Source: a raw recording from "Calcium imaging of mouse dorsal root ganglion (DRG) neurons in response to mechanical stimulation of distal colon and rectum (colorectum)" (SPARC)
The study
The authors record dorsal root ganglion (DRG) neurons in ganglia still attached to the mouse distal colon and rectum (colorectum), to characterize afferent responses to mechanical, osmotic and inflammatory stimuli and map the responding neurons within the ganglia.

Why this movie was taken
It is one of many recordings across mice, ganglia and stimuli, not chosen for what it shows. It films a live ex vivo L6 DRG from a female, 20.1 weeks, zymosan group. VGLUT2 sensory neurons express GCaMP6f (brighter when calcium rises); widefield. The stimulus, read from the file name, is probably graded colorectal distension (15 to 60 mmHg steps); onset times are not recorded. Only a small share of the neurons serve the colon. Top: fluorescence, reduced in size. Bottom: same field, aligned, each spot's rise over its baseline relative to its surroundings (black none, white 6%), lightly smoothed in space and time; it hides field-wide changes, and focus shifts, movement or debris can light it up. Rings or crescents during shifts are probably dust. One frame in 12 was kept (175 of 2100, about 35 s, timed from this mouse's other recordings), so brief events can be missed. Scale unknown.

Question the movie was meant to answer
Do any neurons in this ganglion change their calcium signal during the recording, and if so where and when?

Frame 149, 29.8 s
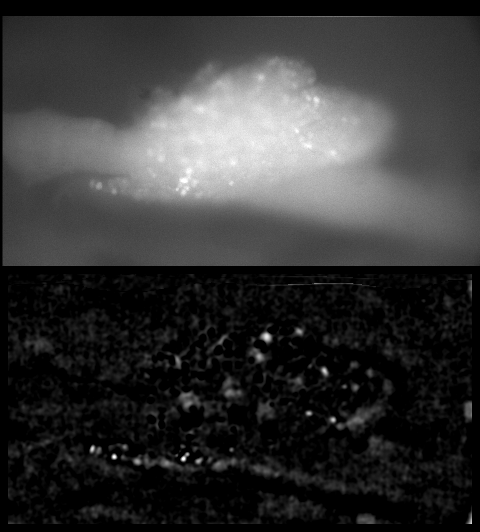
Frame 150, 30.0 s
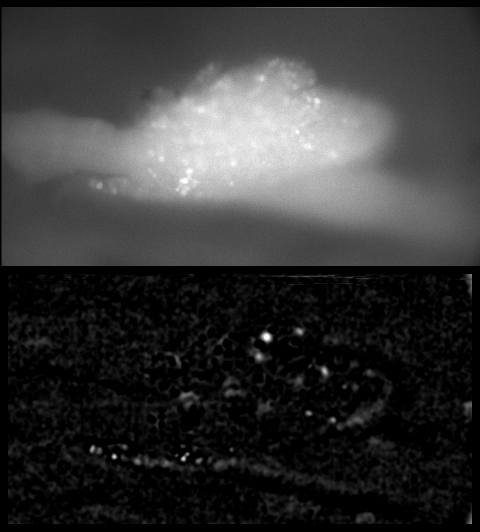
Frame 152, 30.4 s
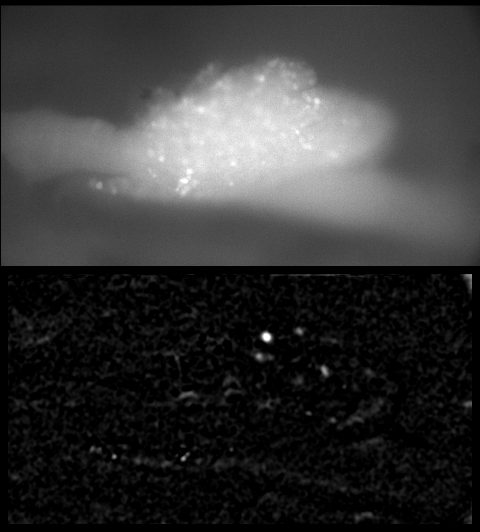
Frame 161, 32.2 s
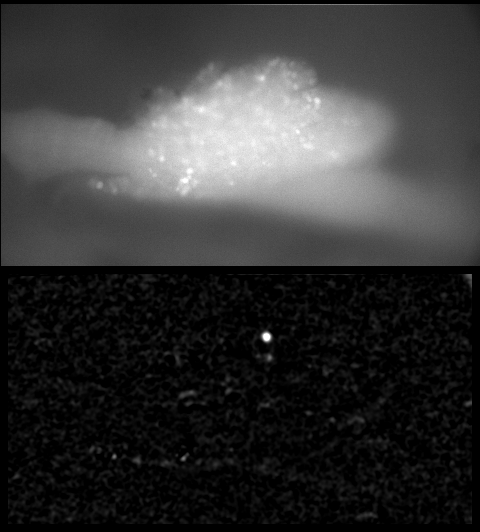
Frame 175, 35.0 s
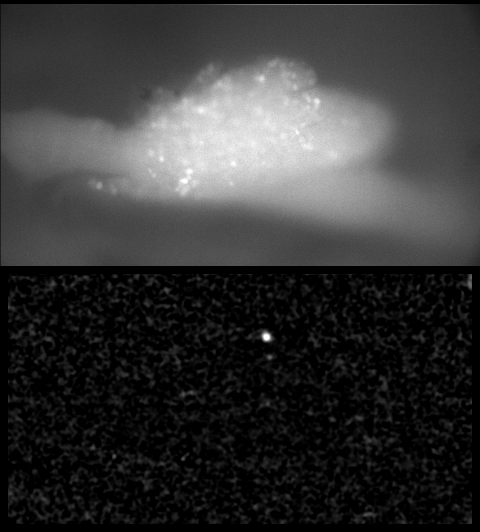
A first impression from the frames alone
The ganglion does not fully return after the last displacement, and the early responders fall silent at a residual offset close to one at which they fired before. Seen: after the fourth return the dust arcs and faint lower-margin somata persist from about 31 to 33 s, weaken at 34 s and are nearly gone at 35 s. The arcs resemble those at 14.9 s, when the upper-middle, upper-edge and shoulder cells were all raised. At 32-33 s those three are at or near baseline while the fourth stays high, and its decline begins roughly as the arcs fade. Inference: if ganglion position reports pull on the nerve, the tissue relaxes slowly and afferent output depends on history, with early cells adapted or unloaded on the way down. The fourth neuron's apparent after-discharge may then be firing under residual stretch. The earlier notes treat the displacement as over and do not weigh this.

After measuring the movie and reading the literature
Ganglion stays shifted after gut stretch; neurons quieten
After the last and strongest stretch of the gut, one sensory ganglion stays about a quarter of the way displaced while its three early-responding neurons fade within a few seconds, most simply because the pressure has probably ended and the ganglion's position is not a gauge of pressure.

The test that would settle this, neuronal signal against logged gut pressure, cannot be run: no pressure or valve times come with the data. What follows separates what is seen from what is inferred, in one ganglion of one mouse.

Distending the colorectum drags the attached ganglion. The first reader saw that it had not returned after the last pull, that three early neurons were quiet at an offset where they had been active, and that a fourth stayed bright.

Seen: the offset is real. The ganglion rises in four blocks to 16 px and drops to 4 px by 31.2 s, a quarter of its peak, then hardly moves (4.1 to 3.7 px). The dust arcs hold steady at 0.97-1.05 of their second-step amplitude, so the claimed match between fading arcs and the fourth cell's decline is not there.

Seen: at equal offset, 3 of 3 early cells are lower after the last step than on the second (-1.9, -3.2, -2.1%) and the fourth is higher (+8.8%). None of 300 control regions fell outside -0.71 to +0.48. Motion, dust or processing alone would not give this. They reach near-baseline at 32-34 s rather than at once.

Inferred: pressure was on at 14-16 s and off by 32 s. The methods paper uses four 5-s steps, and 3 of 3 distension movies share a four-block timetable ending near 30 s. Then the early cells are fading after the stimulus, and position is a poor gauge of pressure. A residual occurs in 3 of 3 distension and 0 of 2 shear movies. In Lyr2_2d two cells are raised at 1.0 px and near baseline at 1.7 px.

Against this simple account: the upper-edge cell stayed at +5.9% through the second gap, when pressure should also have been off. A late cell in Lyr2_2d was still +3.0% at the end. Two shear responses adapted during flow. History dependence is therefore not excluded.

The fourth cell does not need residual stretch. It ignored the same offset earlier, began before release, and shows a similar slow rise and plateau in one shear movie without a held offset. It was not seen in the other two distension movies, which are other focal layers. Sustained firing and slow calcium clearance cannot be told apart.

The source paper treats this movement as an artefact, and its Figure 3C caption suggests such shifts are plotted. The nearest known result is hysteresis of bladder afferents against measured pressure (PMC4983075). What remains as new is small: a stepwise residual offset, and a caution not to read nerve tension from ganglion position.

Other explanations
(1) True history dependence: early cells adapted or unloaded. For: matched-offset amplitudes differ; shear responses of the shoulder cell and of the upper-middle position in Lyr2 shear adapt during continuing flow; upper-edge fires in the second gap but not after the last step at a larger offset. Against: pressure was probably zero, so no special history is needed; the decay half-times (1.0-1.6 s) are close to those after earlier releases where measurable (0.8-1.2 s). Untestable without pressure and wall strain. About 0.15. (2) Residual stretch drives the fourth cell. For: bright while the offset remains; another late cell (271,76 in Lyr2_2d) is also raised during a residual. Against: silent at 4 px on the second step; began before release; similar waveform in shear; offset nearly constant while it declines; no such response at its projected place in the other two distension movies, though these are other focal layers. About 0.07. True after-discharge versus slow calcium clearance is undecided. (3) Focus, dust or registration artefact for the cell signals. Against: 300-ROI matched control. For: small focus or tilt change (lower-margin spots +0.5 to +1.2%, upper-region sharpness 3.19 against 3.33). About 0.03. (4) Incomplete venting after 60 mmHg. Explains the offset but predicts low-threshold cells still firing. About 0.05.

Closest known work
Nearest, PMC4983075 (opened, keyword passages only): cat bladder afferents fire differently at the same pressure depending on history; muscle and neural causes discussed. Same: visceral afferent output at a matched mechanical variable depends on history. Differs: measured pressure and spikes, bladder; here only ganglion position, with pressure probably off. PMC7991386 (opened): same preparation, reports and corrects the displacement, no analysis of a residual in the passages read. PMC6513768 (opened, keyword passages only): same group, same 5-s steps and shear; mentions the need to limit DRG movement. PMC7712174 (not opened, listing only): colorectal mechanics review. Left as new: only that the ganglion keeps a stepwise offset after distension in 3 recordings of one ganglion.

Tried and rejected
Bottom-panel arcs as a position gauge: rejected, since their apparent fading was not borne out by template amplitude. My first statement that distension-responsive cells in the other movies were back near baseline was too wide: (271,76) in Lyr2_2d is not. Half-time of the upper-edge cell after step 3 could not be measured, because it stayed high. An objective search for more responders returned mostly dust, edge and focus-driven spots, its output was cut off, and it was not used. Projected places of upper-edge, shoulder and fourth cells show no clear sustained response in the Lyr2 and Lyr3 distension movies; these are other focal layers, so this is not evidence that the cells were silent. Spot (215,162) in Lyr3_3d drifts from the start and was excluded. Brightness and sharpness checks: small residual change only. Cross-layer start registrations (3.8-6.7 px, with x shifts of 2-3 px) were not used for carry-over. Could the processing have made this? The border is a by-product of the dataset preparers' alignment and is quantised to about 0.5 px, but 4 px is well above that and the raw end-versus-start registration agrees (4.1 px). Ring-subtraction used the fluorescence panel, not the smoothed one. Keeping 1 frame in 12 cannot create second-long changes but hides spikes; widefield projection can mix out-of-focus neighbours. Literature searches: checks.

